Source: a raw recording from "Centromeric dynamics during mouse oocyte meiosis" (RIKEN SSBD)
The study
A collection of confocal time-lapses of mouse oocytes in meiosis, concerned with SUMO, PIAS ligases, Sgo2 and PP2A at centromeres, and with centromeric cohesion. Other films in the set show CENP-C fused to PIAS1 or to its dominant-negative C350S form, and that form without CENP-C.

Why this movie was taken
It is one of several recordings of oocytes expressing mNeonGreen-CENP-C with no PIAS1 attached, probably the comparison for the PIAS1 fusions (the record does not say so). Left: fluorescence, maximum projection of 10 planes 2.7 µm apart; green is mNeonGreen-CENP-C, a centromere protein, and magenta is H2B-mCherry (chromosomes). Right: transmitted light, middle plane only. Each panel is 30 µm wide. There are 59 frames about 15 min apart, 0 to 872.7 min; one is missing and black. The starting stage and any drug treatment are not stated. Objects at different depths overlap in the projection. Contrast is fixed per channel, gamma is 0.8, images are smoothed and bleaching is uncorrected. Whole-field jumps are probably microscope re-centring.
Question the movie was meant to answer (inferred): how do the chromosomes and the CENP-C signal behave over time in an oocyte expressing CENP-C without a PIAS1 fusion?

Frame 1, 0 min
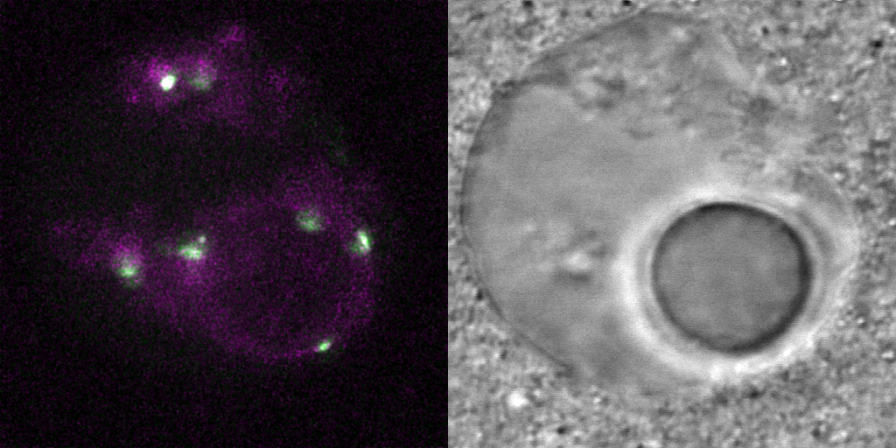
This mouse oocyte is still arrested in prophase I, with its nucleus, the germinal vesicle, intact: transmitted light shows a smooth, roughly 26 µm nucleus bounded from granular cytoplasm, holding a dense nucleolus about 10 µm across. H2B-mCherry is faint and diffuse, so the chromatin is decondensed; part of it lines the nucleolus as a thin, uneven rim, while other patches lie toward the nuclear periphery.

CENP-C, which in other work binds CENP-A nucleosomes and links them to the outer kinetochore, is concentrated in only about seven clusters. A mouse oocyte has 20 bivalents, so many centromeres must be grouped, probably in shared heterochromatin chromocentres, although overlap in the projection lowers the count. Several clusters lie at or near the nucleolar edge, and one distant cluster coincides with strong H2B, suggesting compact chromatin. A dim CENP-C haze also fills the nucleoplasm, about three times the cytoplasmic level as displayed, so an unbound pool is being held inside a working nuclear envelope.

Normally, once meiosis resumes, the envelope breaks down, bivalents condense and a spindle aligns them. Arm cohesin is then cleaved in anaphase I, while Sgo2-PP2A protects centromeric cohesin so that sister chromatids stay paired until meiosis II. Related films place the SUMO ligase PIAS1 at centromeres through CENP-C; this one probably shows how chromosomes behave with the CENP-C carrier alone. Whether the oocyte has been released from arrest cannot be told yet.

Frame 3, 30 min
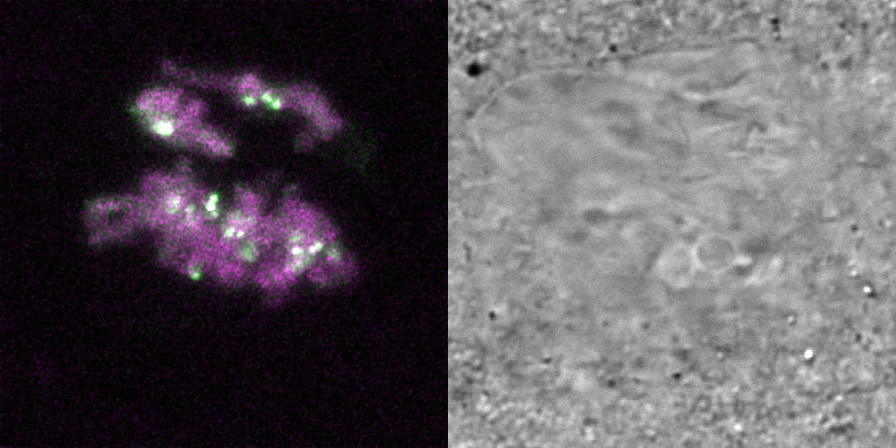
The oocyte has left prophase arrest, settling the earlier doubt: germinal vesicle breakdown is under way by 15 min. By then the nucleus has lost its sharp outline, the nucleolus has shrunk from about 10 to 7 µm, and the unbound CENP-C that filled the nucleoplasm has fallen to the cytoplasmic level. The pool has evidently leaked out, so the envelope is already permeable although its contour can still be traced. By 30 min the nucleolus is gone from the imaged plane, leaving two small round bodies, possibly remnants or vesicles. A faint curved boundary persists on one side, perhaps residual envelope. The usual driver is CDK1-cyclin B, which phosphorylates lamins, pore proteins and nucleolar components.

The chromosomes condense mostly in the second 15 min, as H2B changes from a faint haze into bright, thick masses, probably with condensin acting. Chromatin that rimmed the nucleolus draws together where that body dissolved, while a second group remains apart. CENP-C clusters begin breaking into smaller foci at 15 min, and more than a dozen are visible by 30 min, so grouped centromeres are probably separating as chromocentres loosen. Individual bivalents are still unresolved, and no spindle alignment is evident.

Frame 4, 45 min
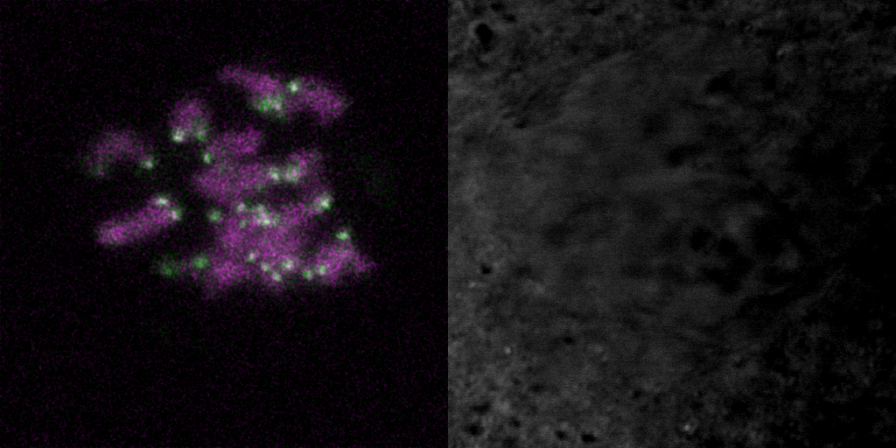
The condensing chromatin is resolving into individual chromosomes, the step that prepares bivalents for spindle capture. The thick masses of 30 min have partly split into separate bodies, clearest at the edge of the group, where one compact rod about 6 µm long carries two CENP-C foci at one end. Mouse chromosomes are telocentric, so terminal CENP-C fits. The two foci are probably the paired homologs' centromeres, still close together because no spindle tension has stretched the bivalent, although sister centromeres or overlap cannot be excluded.

CENP-C now forms roughly 25-30 small foci, supporting continued chromocentre separation; 20 bivalents with fused sister centromeres would give about 40.

The gap between the two chromatin groups is partly bridged, but their overall spread has hardly changed, so the chromosomes have been redistributed without yet gathering into a plate. Microtubules or actin may be moving them; neither is labelled. Transmitted light is too dim here to follow the envelope remnant or round bodies.

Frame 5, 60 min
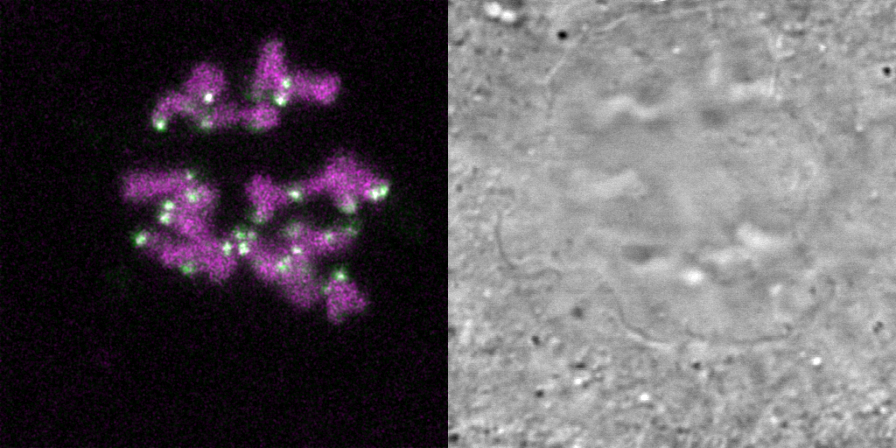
The oocyte is individualizing its bivalents within a region still bounded by envelope remnants. The dense central chromatin has opened into shorter rods and branched bodies with clearer gaps, and H2B outlines them more sharply, so condensation probably continues. Several refractile bodies in transmitted light coincide with these chromosomes. CENP-C still forms about 30 foci, often in close pairs, including at chromosome ends, with no consistent orientation.

Thin, wavy, broken lines enclose a smooth area about 22 µm across, while granules remain largely outside. Envelope breakdown therefore left sheets, possibly with associated membranes, that have not yet dispersed, and organelles have barely invaded.

The chromosomes still span about 18 µm, and a clear gap separates one group from the rest, so the bridging noted at 45 min was probably transient or an overlap in projection. In other mouse oocytes, microtubules later gather chromosomes into a belt around the forming spindle; neither a belt nor a plate is visible here.

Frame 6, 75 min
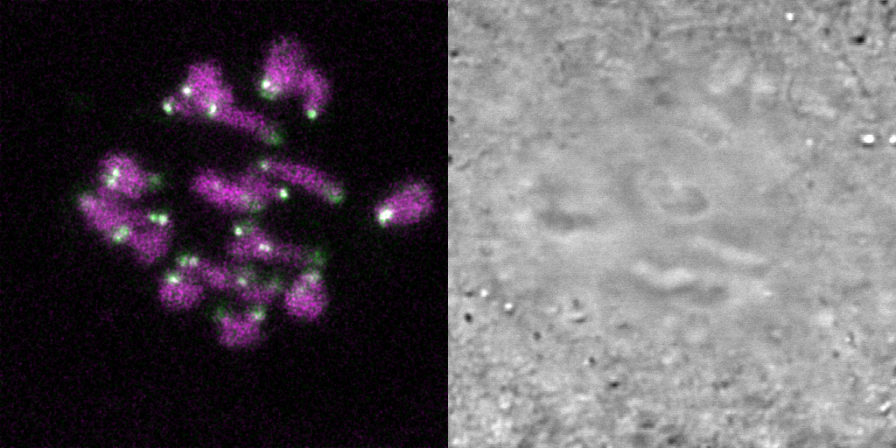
The bivalents have moved apart and begun to take an orientation, the first sign here of organized forces on the chromosomes. The joined masses of 60 min are now mostly separate bodies in a loose rosette about 18-21 µm across, and one lone bivalent lies a few micrometres outside. Around the rim, many chromosomes turn their CENP-C ends inward and their arms outward, including the outlier. In other mouse oocytes, a central microtubule mass arranges early prometaphase chromosomes this way, with kinesins pushing the arms outward. That is the likely cause here, although no microtubules are labelled.

A few inner bodies are slim rods; one, about 5-6 µm long, has CENP-C at both ends, as expected if homologous centromeres are being pulled apart against chiasmata. An overlap of two chromosomes could look the same. Close doublets, about 0.6 µm apart, may therefore be sister centromeres rather than homologs, weakening the 45 min reading.

The wavy envelope remnants around the chromosomes are mostly gone from the imaged plane, but granules still largely spare the central area. No plate has formed.

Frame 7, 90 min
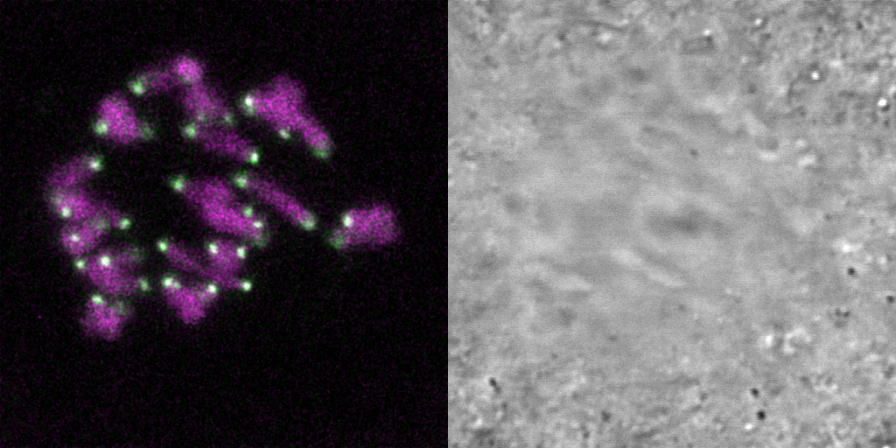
The bivalents are being stretched, with their centromeres pulled apart while the arms stay joined. CENP-C now forms sharper foci, roughly 35 of them, near the 40 expected with fused sisters. Many sit in pairs 2-5 µm apart at opposite ends or corners of one H2B body, where most bodies at 75 min showed a close doublet or a blurred cluster. Microtubules probably pull homologous centromeres outward while chiasmata, held by arm cohesin, resist. Some of the 75 min doublets may therefore have been homologs after all, although individual pairs cannot be tracked across this gap.

Several inner bivalents lie roughly parallel, a possible hint of a shared spindle axis, but rim bivalents point in various directions. They form an open arc around a chromatin-poor area, consistent with an early prometaphase belt. The lone bivalent now shows two foci, both facing the group. The main group still spans about 19 µm and no plate has formed, so stretching precedes alignment.

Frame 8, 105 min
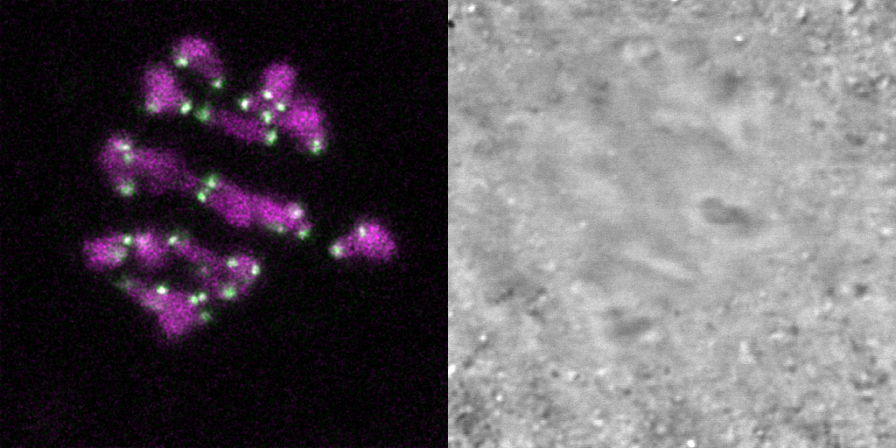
The bivalents are sorting into three roughly parallel rows, so forces on them are becoming directional, although no plate has formed. The open centre of the 90 min arc is now crossed by a row about 14 µm long, separated from the upper and lower groups by chromatin-free lanes 2-3 µm wide. Slim bivalents in the upper and middle rows point the same way as the lanes, with CENP-C at opposite ends about 5-6.5 µm apart. This strengthens the earlier hint of a shared axis. Microtubule bundles probably fill the lanes and pull homologous centromeres along them, but rotation of the whole assembly could also change the projected pattern.

Around the rim, many CENP-C ends still face inward with arms outward, so biorientation is probably incomplete. Some 33 foci are countable, and close doublets remain ambiguous between sister centromeres and neighbouring bivalents. The lone bivalent keeps both foci toward the group, now about 2 µm apart, and has not joined it.

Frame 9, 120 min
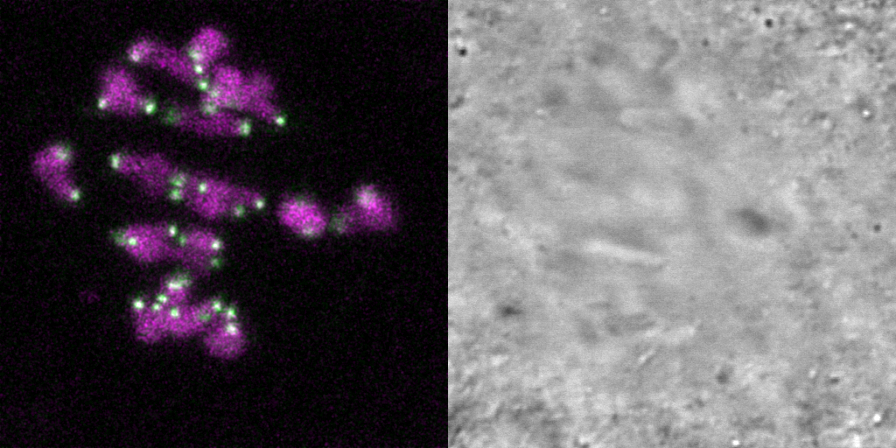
The bivalents are spreading outward rather than gathering, while those in the interior keep a common axis. The group's span across the rows has grown from about 20 to 22 µm, and the lower group has opened, leaving one row separated from the bivalents below. The middle row has shortened from 14 to about 10 µm. One bivalent, probably its former end member, now lies about 3 µm beyond it, with both CENP-C foci facing inward and its arms outward. A compact body also now sits between the other end and the lone bivalent, although movement from another depth could explain this.

Interior bivalents remain stretched, including one with CENP-C about 5 µm apart at its ends. The outlying bivalents lie along this axis, so they may be near developing poles and not yet bioriented. A growing, elongating microtubule mass, with arm-bound kinesins pushing outward, could cause this spreading. Granules still stay outside, and no plate has formed.

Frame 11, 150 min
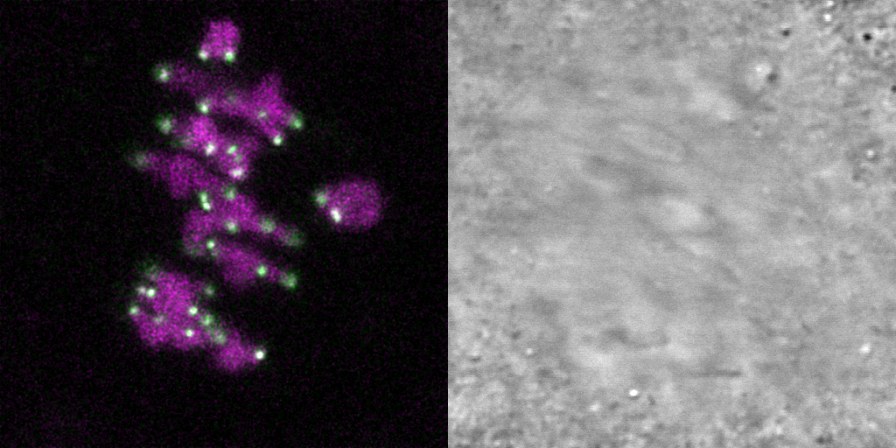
The bivalents are starting to congress: outliers along the stretch axis rejoin the group, which narrows into a ragged band across that axis, a prometaphase belt seen side-on but not yet a tight plate. By 135 min the bivalent on one side has moved up against the rows, and by 150 min no body lies apart there, so the outward spread noted at 120 min was partly temporary. The band stays about 23 µm long, but its main part is now only about 8-11 µm deep.

Many bivalents lie parallel with CENP-C toward opposite ends, some about 5.5-6 µm apart, so more are probably bioriented. Faint streaks run the same way in transmitted light and may be spindle fibres.

Attachment remains uneven. On the opposite side, the two outliers have merged in projection, their CENP-C facing the group and arms outward, as if held near a pole. The bivalent at one band end has both foci inward, about 1.7 µm apart, and the other end remains clumped.

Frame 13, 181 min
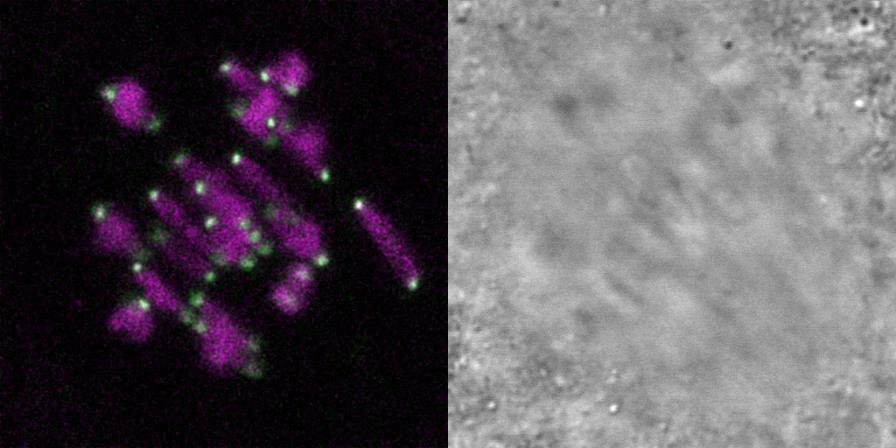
The spindle axis appears to be turning while bivalent stretching spreads, and the band described at 150 min does not hold. The parallel bivalents swing together by roughly 25° over the half hour, and transmitted-light streaks lie close to the new direction, so the whole spindle has probably rotated.

By 166 min the outlying mass has moved up against the band, but by 181 min the chromosomes scatter again, over about 18 µm along the axis as well as across it. Tilt alone fits poorly, because many bivalents still project at full length. The 150 min congression was therefore partly temporary, or the belt is loosening as the spindle elongates.

Biorientation nevertheless looks more widespread. A separate slim rod carries CENP-C at both tips, about 6.5 µm apart and parallel to the interior bivalents, and another isolated body also has foci at opposite ends. Cohesin-held chiasmata are probably resisting opposed pulls even away from the equator, so tension is arising before alignment. One small body still lies across the axis.

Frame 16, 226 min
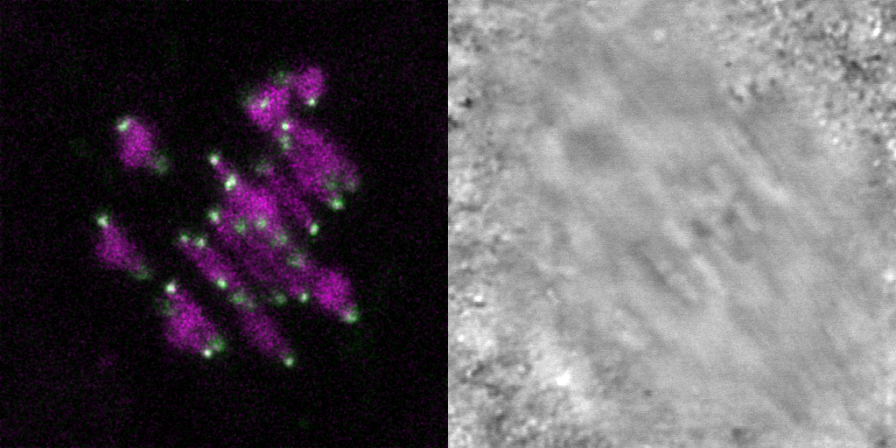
The spindle axis has settled, and the oocyte is now in a bipolar prometaphase where most bivalents are stretched along that axis but not yet held at the equator. The turning inferred at 181 min has stopped: bivalents keep nearly the same direction across the 45 min, and long parallel streaks in transmitted light, probably microtubule bundles, follow it clearly. CENP-C lies at opposite ends of most resolvable bodies, and the small crosswise body has not been distinct since 196 min.

Position remains unstable. The slim 6.5 µm rod moves against the group by 196 min, stands apart again at 211 min, and is no longer separate at 226 min; the off-equator bivalent at one pole-facing side also approaches, then parts. Both keep CENP-C at their two ends, so they probably stay bioriented while unequal, still-changing microtubule pulls shift them. In other mouse oocytes, kinetochore attachments stabilise only slowly during a prolonged prometaphase. The chromosomes are slightly less scattered along the axis, but no plate has formed.

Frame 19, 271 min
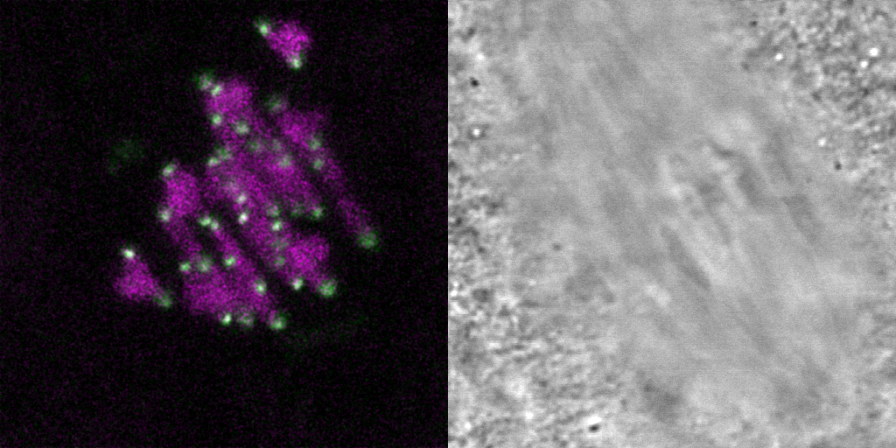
The bivalents are gathering more closely around the equator while still being tugged along a steady spindle axis. By 241 min the pole-side bivalent that stood apart has joined the group, and one separating toward the opposite pole at that time is back against it by 271 min. Bivalent centres now span about 13 µm along the axis, against roughly 16 µm at 226 min, forming a ragged, slanted band.

Alignment remains dynamic. A slim bivalent, stretched to about 7 µm, projects toward one pole at 241-256 min; by 271 min a similar rod projects toward the other. It may have crossed the equator, as expected from shifting opposed pulls, but identity is uncertain. Compact bivalents separate their centromeres by only about 3 µm, including one isolated at the band's end; chiasma position or number probably explains some of this difference. Nearly 40 CENP-C foci are countable, matching 20 bivalents with mostly fused sister centromeres. There is still no tight plate and no sign of homolog separation.

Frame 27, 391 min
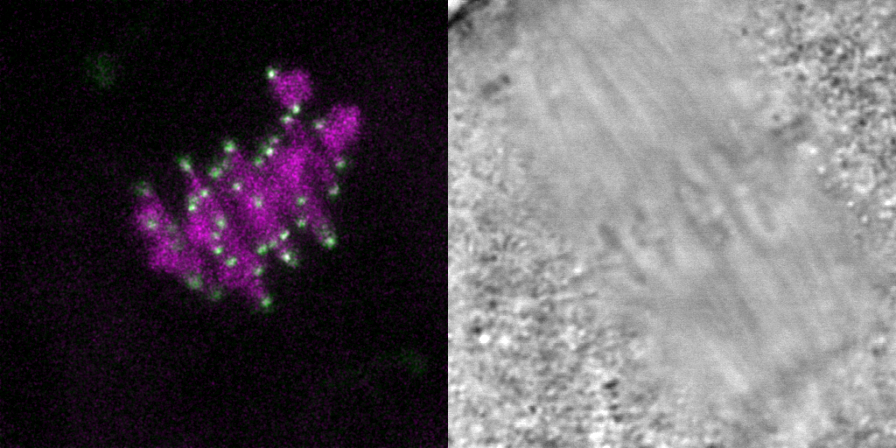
The bivalents congress into a loose metaphase I plate. Most of the gathering comes between 286 and 316 min: the slanted, scattered group becomes a band across the spindle axis, and the isolated bivalent at its end is drawn in. By 391 min bivalent centres span roughly 7 µm along the axis, against 13 µm at 271 min. CENP-C now fringes much of both pole-facing edges, as expected once opposing pulls roughly balance at the equator. One compact bivalent projects toward a pole, its CENP-C foci still at opposite ends about 3 µm apart, so it is probably bioriented but off-centre.

Faint CENP-C patches on opposite sides move from about 18 µm apart at 271 min to 25 µm at 316 min and 28 µm at 391 min, so pole material is probably still sorting outward while the bivalents congress. The spindle itself need not be lengthening, because its smooth fibre zone already runs at least 30 µm along the axis at 271 min. A similar faint band lay on the nuclear edge at 0-15 min and was in pieces by 45-60 min. In other mouse oocytes, acentriolar microtubule-organizing centres stretch along the nuclear envelope, fragment and regroup into two poles (PMC4501430), so these patches may mark such centres. The dark edge appearing beyond one spindle end may be the cortex, which would fit spindle migration, but this is uncertain. Homologs stay joined, so arm cohesion holds and anaphase I has not begun.

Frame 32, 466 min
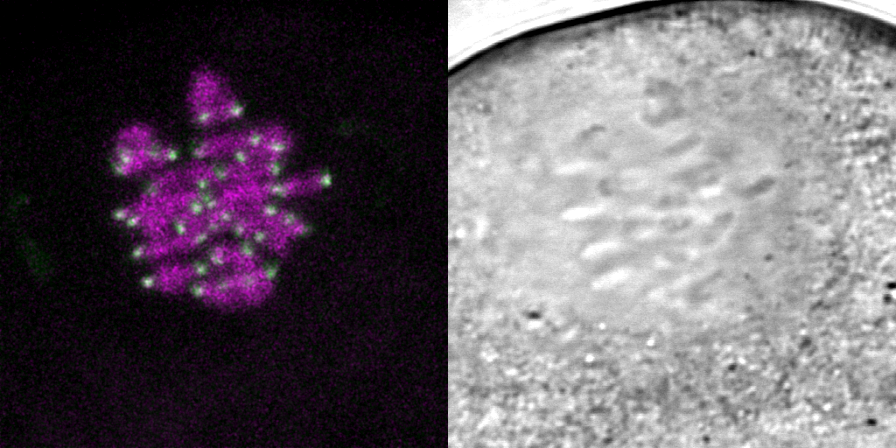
The metaphase I spindle holds its tightest plate so far, then turns and comes to lie nearer the cell surface, without homolog separation. At 421-436 min nearly all bivalents sit in a band about 8.5 µm deep, against roughly 11 µm at 391 min, with most protruding bodies drawn in. The bivalents and transmitted-light fibres then swing together, slowly at first and fastest between 436 and 451 min, through roughly 65-75° in projection by 466 min. One pole pointed broadly toward the surface at 391 min; the axis now runs roughly parallel to it.

The dark edge is now clearly the cortex, supporting the earlier suggestion, and its distance from the chromosome centre falls from about 19 to 12-13 µm. In other mouse oocytes, formin-2-dependent actin and myosin drive migration; cell rolling or a change of imaged level could contribute here.

From 451 min the chromosomes again spread about 12 µm along the axis, but in the same step the pole-like CENP-C patches close from about 28 to 21 µm and the spindle's smooth zone looks shorter and rounder. A spindle tilted out of plane explains both, so alignment has probably not been lost. A bivalent at the plate's cortical edge has both CENP-C foci inward, 2.2 µm apart along the axis, compatible with biorientation with arms displaced outward.

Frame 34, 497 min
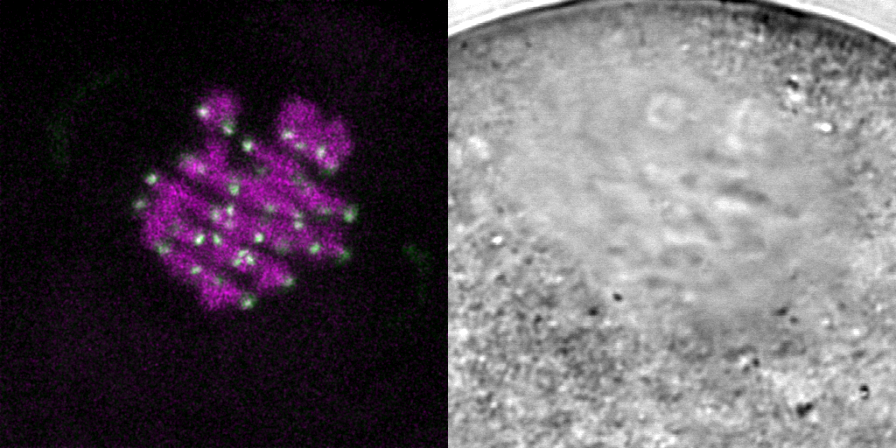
The metaphase I spindle reverses and swings back as a unit, and homologs still have not separated. Its bivalents and transmitted-light fibres turn together by roughly 25-40°, opposite to the swing that ended at 466 min. The faint opposed CENP-C patches turn back by about 40° too and stay about 23-26 µm apart, which strengthens their reading as spindle poles. The axis was nearly parallel to the cortex at 466 min and is now up to about 20° off it, bringing the other pole slightly closer to the surface. The nearest cortex also shifts in the same direction, by less. Spindle-pushing forces from cortical or cytoplasmic actin are possible, but a roll of the whole round oocyte probably contributes.

The chromosomes remain about 13 µm from the cortex, so migration has not visibly advanced. CENP-C spreads roughly 14 µm along the axis, but the plate is about as wide as this, and a tilt of 25-35°, enough to shorten the poles from 28 to 23-26 µm, would widen its projection that much. Loosened alignment is therefore not needed to explain it, though not excluded.

At the plate's cortical edge, bivalents keep CENP-C inward and arms outward. One has foci 2.1 µm apart along the turning axis, so it probably remains bioriented with its chiasmata intact.

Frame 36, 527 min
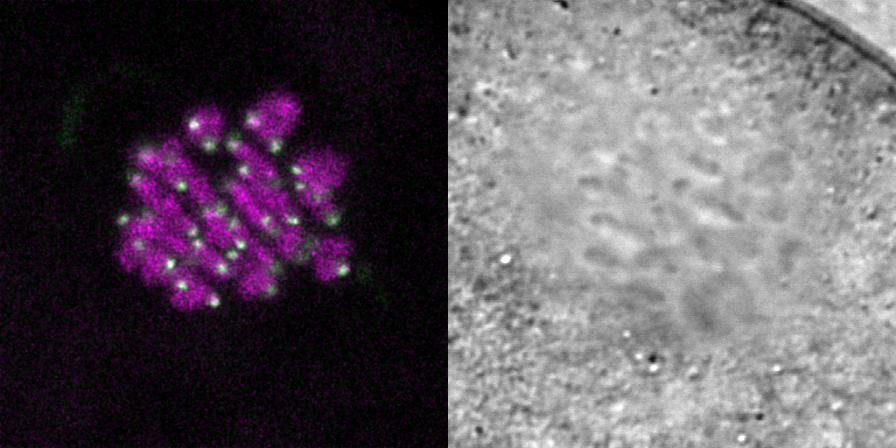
The oocyte stays in metaphase I while its spindle turns more slowly in the same direction, still without homolog separation. The bivalents swing together by roughly 15-20°, less than in the previous half hour, and the broad pole patches follow less clearly, remaining about 22-25 µm apart. The nearest cortex shifts around the spindle in the same direction, leaving the axis nearly parallel to it. That favours rolling of the oocyte over independent spindle rotation, although both may contribute. The chromosomes lie about 15 µm from the cortex, so migration has not advanced.

Along the cortical side, rounded bivalents carry inward-facing CENP-C pairs, two of them about 1.7 and 2.3 µm apart and aligned with the turning axis. Their kinetochores probably stay bioriented while arms are pushed outward. Another body separates from the group's edge near one pole, its bright CENP-C focus facing that pole. The spread along the axis stays near 14 µm while the poles still look foreshortened, so tilt can still account for most of it, and chiasmata evidently hold homologs together.

